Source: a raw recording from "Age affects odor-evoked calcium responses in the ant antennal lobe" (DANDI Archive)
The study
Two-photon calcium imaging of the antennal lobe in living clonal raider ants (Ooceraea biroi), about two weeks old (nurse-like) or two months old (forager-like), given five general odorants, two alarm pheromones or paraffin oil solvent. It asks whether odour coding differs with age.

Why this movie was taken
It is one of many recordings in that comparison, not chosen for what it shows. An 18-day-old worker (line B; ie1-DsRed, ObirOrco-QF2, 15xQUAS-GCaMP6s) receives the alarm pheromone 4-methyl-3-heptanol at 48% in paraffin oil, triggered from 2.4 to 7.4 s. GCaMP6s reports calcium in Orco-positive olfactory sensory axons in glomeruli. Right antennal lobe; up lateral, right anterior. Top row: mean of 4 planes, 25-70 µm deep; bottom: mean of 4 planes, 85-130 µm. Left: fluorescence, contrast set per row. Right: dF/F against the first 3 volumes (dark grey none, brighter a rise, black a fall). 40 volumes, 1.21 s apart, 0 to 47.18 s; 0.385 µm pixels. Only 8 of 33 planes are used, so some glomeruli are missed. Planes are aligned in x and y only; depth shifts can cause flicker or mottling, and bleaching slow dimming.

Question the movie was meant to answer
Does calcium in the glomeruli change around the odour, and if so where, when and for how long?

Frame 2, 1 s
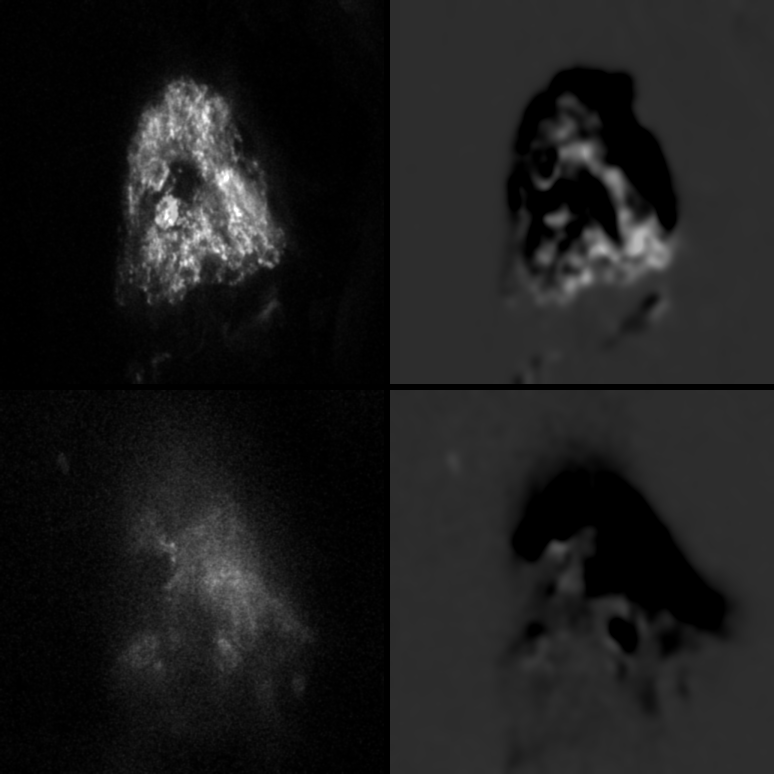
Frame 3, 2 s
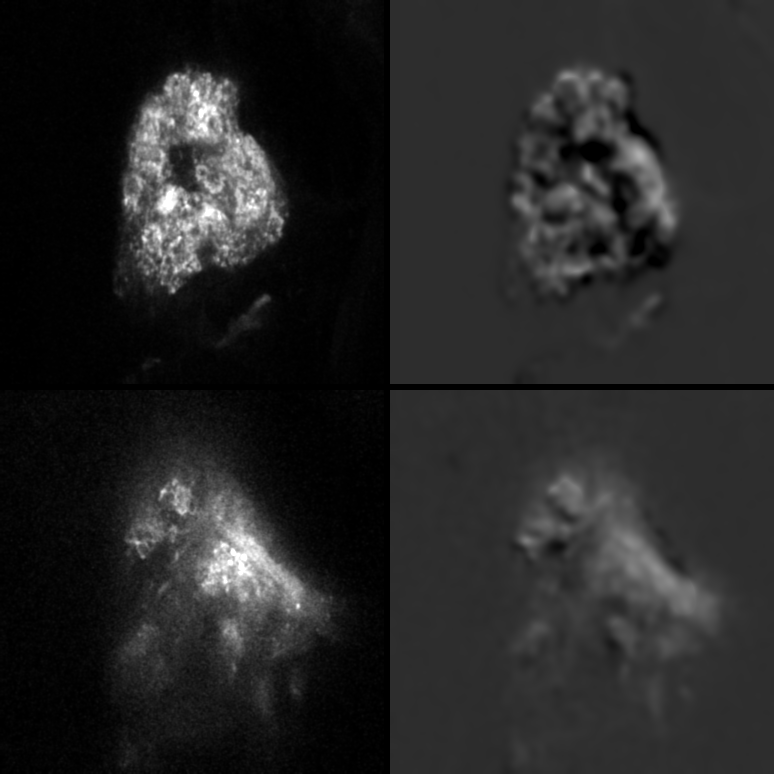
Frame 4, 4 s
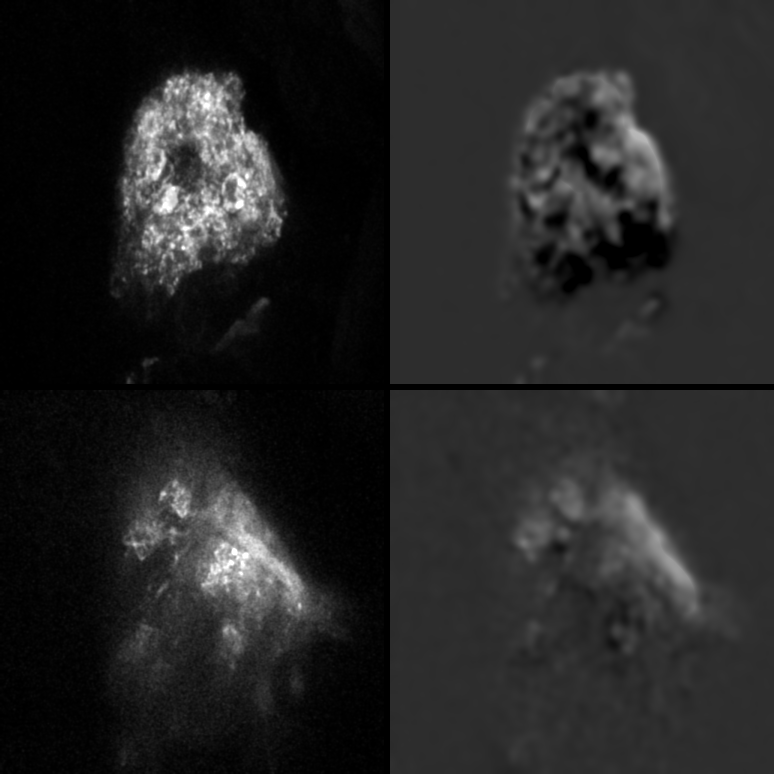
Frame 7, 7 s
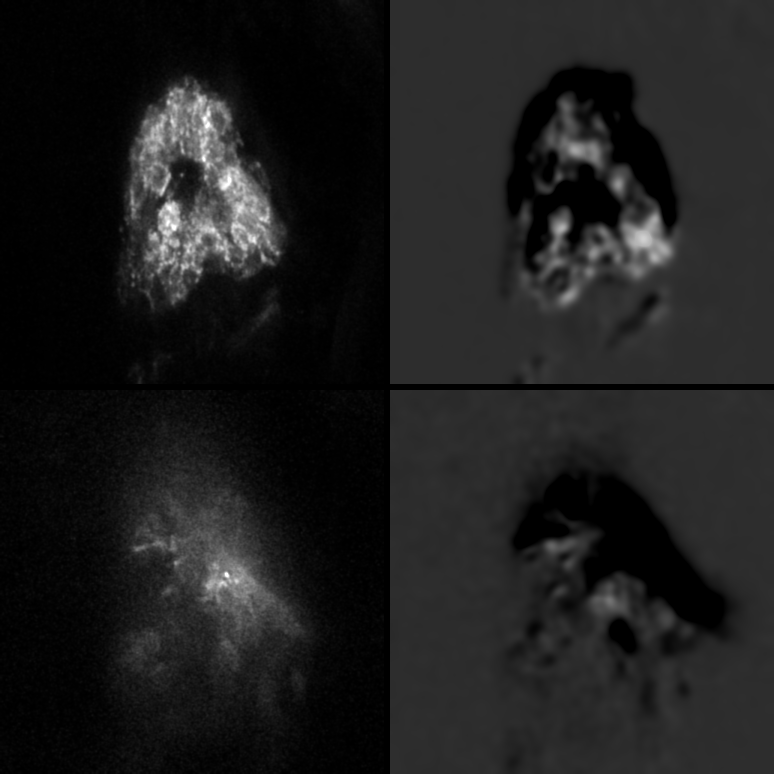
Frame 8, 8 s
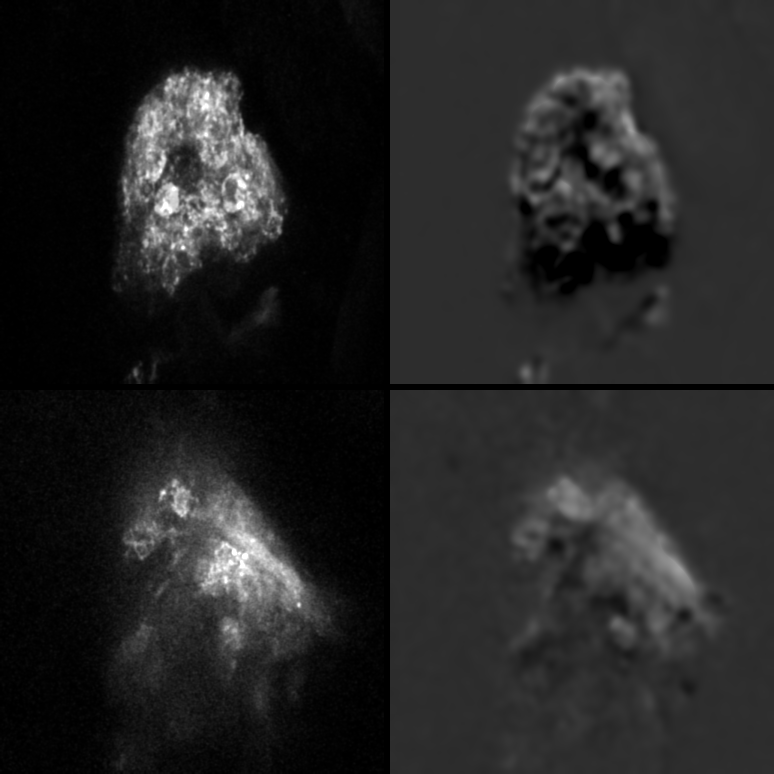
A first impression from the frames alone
Large displacements fall on a 5-3-5-3-5-3 volume pattern, and the late gap is exactly 13 = 5+3+5 volumes. Seen in frames: the strongest one-volume displacements are frames 2, 7, 10, 15, 18, 23, 26 and 39. The intervals are 5, 3, 5, 3, 5, 3 and 13. All eight events lie on two trains with 8-volume spacing (2, 10, 18, 26 and 7, 15, 23, [31], 39), about 9.7 s per train. The expected events near frames 31 and 34 are missing or too weak to see, yet frame 39 is back on the pattern. My notes called this 'every 3 to 6 s' and missed the order. Inference: such alternation is what a steady rhythm sampled too slowly gives, for example a true period near 8/3 or 8/5 of a volume (about 3.2 or 1.9 s), or a faster alias. A pump (heart or antennal circulatory organ, gut, ventilation) that weakens after about 31 s and then returns in phase would fit. The pattern starts before odour, so it is not evoked. It was picked out after looking at eight events, so chance remains possible.

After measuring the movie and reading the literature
An ant's brain jerks at uneven, patterned gaps
In one 47-second recording an ant's smell centre jerked out of position eight times at gaps that look patterned, but neither of the same ant's two other recordings that we opened shows this pattern, so a steady internal pump is unproven.

The tests that would settle the cause could not be run: only 8 of 33 planes, averaged in two groups, are available, with no body video or hardware timing. The tests that could be run on the rhythm came out mixed, and the replication test came out against it: 0 of 2 other clips of this ant fit the rhythm.

What is seen is solid. The lobe is displaced and returns eight times, at volumes 2, 7, 10, 15, 18, 23, 26 and 39, exactly as listed. The expected jerks at 31 and 34 are absent, not merely faint. Landmarks and outline move, so this is motion, not calcium, and the first jerk precedes the odour. Averaging planes cannot create jerks in both depth groups, though it blurs their timing.

The simple form of the proposed cause, equal beats sampled too slowly, fails. At least three jerks span 1.2 s across successive plane groups, while the longest unseen interval is about 0.44 s, so equal beats could not go unseen. This assumes even plane timing and shallow-to-deep scanning, both inferred.

A weaker version remains. Eight of eight jerks lie within 0.28 s of a 3.22 s grid, and five of seven empty beats fall in the unseen part of the volume. Deep images just before those five show small displacements resembling the big jerks (correlations 0.37-0.80). But corrected for choice of residue this is p = 0.042-0.061; two frames (12 and 20) carry it, and the other three alone give p = 0.11-0.13; an off-beat frame, 30, ranks second of 28. Two empty beats were sampled and did not occur. The period is not significant against shuffled intervals (p = 0.22) and is marginal against random gaps (p = 0.017 to 0.037).

Jerks of this kind occur in 3 of 3 opened clips of this ant and 0 of 3 clips of other ants. That favours animal movement over scanner or valve timing, as an inference from few clips. In the other two clips the jerks are mostly late and on no 3.2 s grid.

Candidate sources are muscles of the mouthparts, pharynx, neck or antennae, or a circulatory pump; none was tested. A cockroach antennal heart beats 27.3 +/- 9.8 times a minute, so the rate is not exceptional, and bee imaging fixes the proboscis to stop brain movement. The source paper already reports motion artefacts and excluded trials. What is left as new is the timing in one clip. I favour loosely spaced movement bouts (60%) over a skipping pacemaker (20%).

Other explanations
A. Pacemaker near 3.2 s with skipped or weak beats (about 20%). For: a 3.216 s grid places 8 of 8 jerks within 0.28 s (beats 0, 2, 3, 5, 6, 8, 9, 14), and 5 of 7 empty beats fall in the roughly 0.44 s unseen between the deepest used plane and the next volume. Deep-row images just before (frames 4, 12, 20, 28, 36) are displaced the same way as the big jerks (correlations 0.37, 0.80, 0.61, 0.48, 0.39; single-test p = 0.0016). Against: corrected for choosing among residues p is 0.042-0.061; frames 4, 28, 36 alone give p = 0.11-0.13, so frames 12 and 20 carry it; off-beat frame 30 ranks second of 28 and 32 ranks fourth or fifth; I had seen brightness first; 2 of 7 empty beats (37.0, 40.2 s) were sampled and absent; 1.2 s jerks cannot hide in 0.44 s; 0 of 2 same-ant clips fit.
B. Strictly steady equal beats aliased by the volume rate (the first reader's idea in its plain form): below 5%, contradicted by event duration and the two sampled absent beats.
C. Paired beats on a 9.7 s cycle: about 10%. Fits the first seven events; does not predict the pause.
D. Scanner, piezo or valve timing: about 4%. Against: 0 of 3 other-ant clips and different timing in 2 of 2 same-ant clips; no hardware timing record was available.
E. Calcium signal: about 1%. Outline and landmarks move.

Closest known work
Nearest: PMC11265976 (opened), same data, mentions motion artefacts and excluded trials. What is left as new is only the timing of jerks in one clip, unrepeated. PMC11525290 (opened in part): cockroach antennal heart, 27.3 +/- 9.8 beats/min (about 2.2 s; 3.2 s is within one SD); another species, and no brain displacement in the passage read. PMC4094452 (opened in part): cricket ovipositor pulsatile organs, 0.2-0.5 Hz; another organ and species. PMC9917304 (opened in part): honey bee proboscis fixed 'to avoid movement of the brain'; a known source of motion, no rhythm. PMC12214772 (opened in part): brain motion as a confound in moving fly larvae. PMC2841603 and PMC13733831: opened, no match for movement terms.

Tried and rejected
Equal-beat aliasing at 8/3 or 8/5 volumes: rejected in its plain form. 3.22 s in the ant's other clips: 0 of 2. Weak events at frames 31 and 34: none. Odour locking: not supported; the first jerk starts before the trigger and the same odour in the same ant gave no jerk until about 29 s. Two amplitudes for the two trains: not seen. Weak displacements at predicted frames: corrected p 0.042-0.061, carried by 12 and 20. Period significance: p 0.22 (shuffled), 0.017 (random with 3 s minimum gap), 0.027-0.037 (random 3.3-6.4 s gaps). Searches for insect head pumps moving the brain returned no such report; the authors' earlier methods paper was not found.
Processing: averaging four planes 15 um apart and x-y alignment cannot create the jerks in both rows, but they blur timing, can hide in-plane shift, and leave 25 of 33 planes unseen, so they could create part of the apparent 5-3 regularity and of the weak partial displacements.

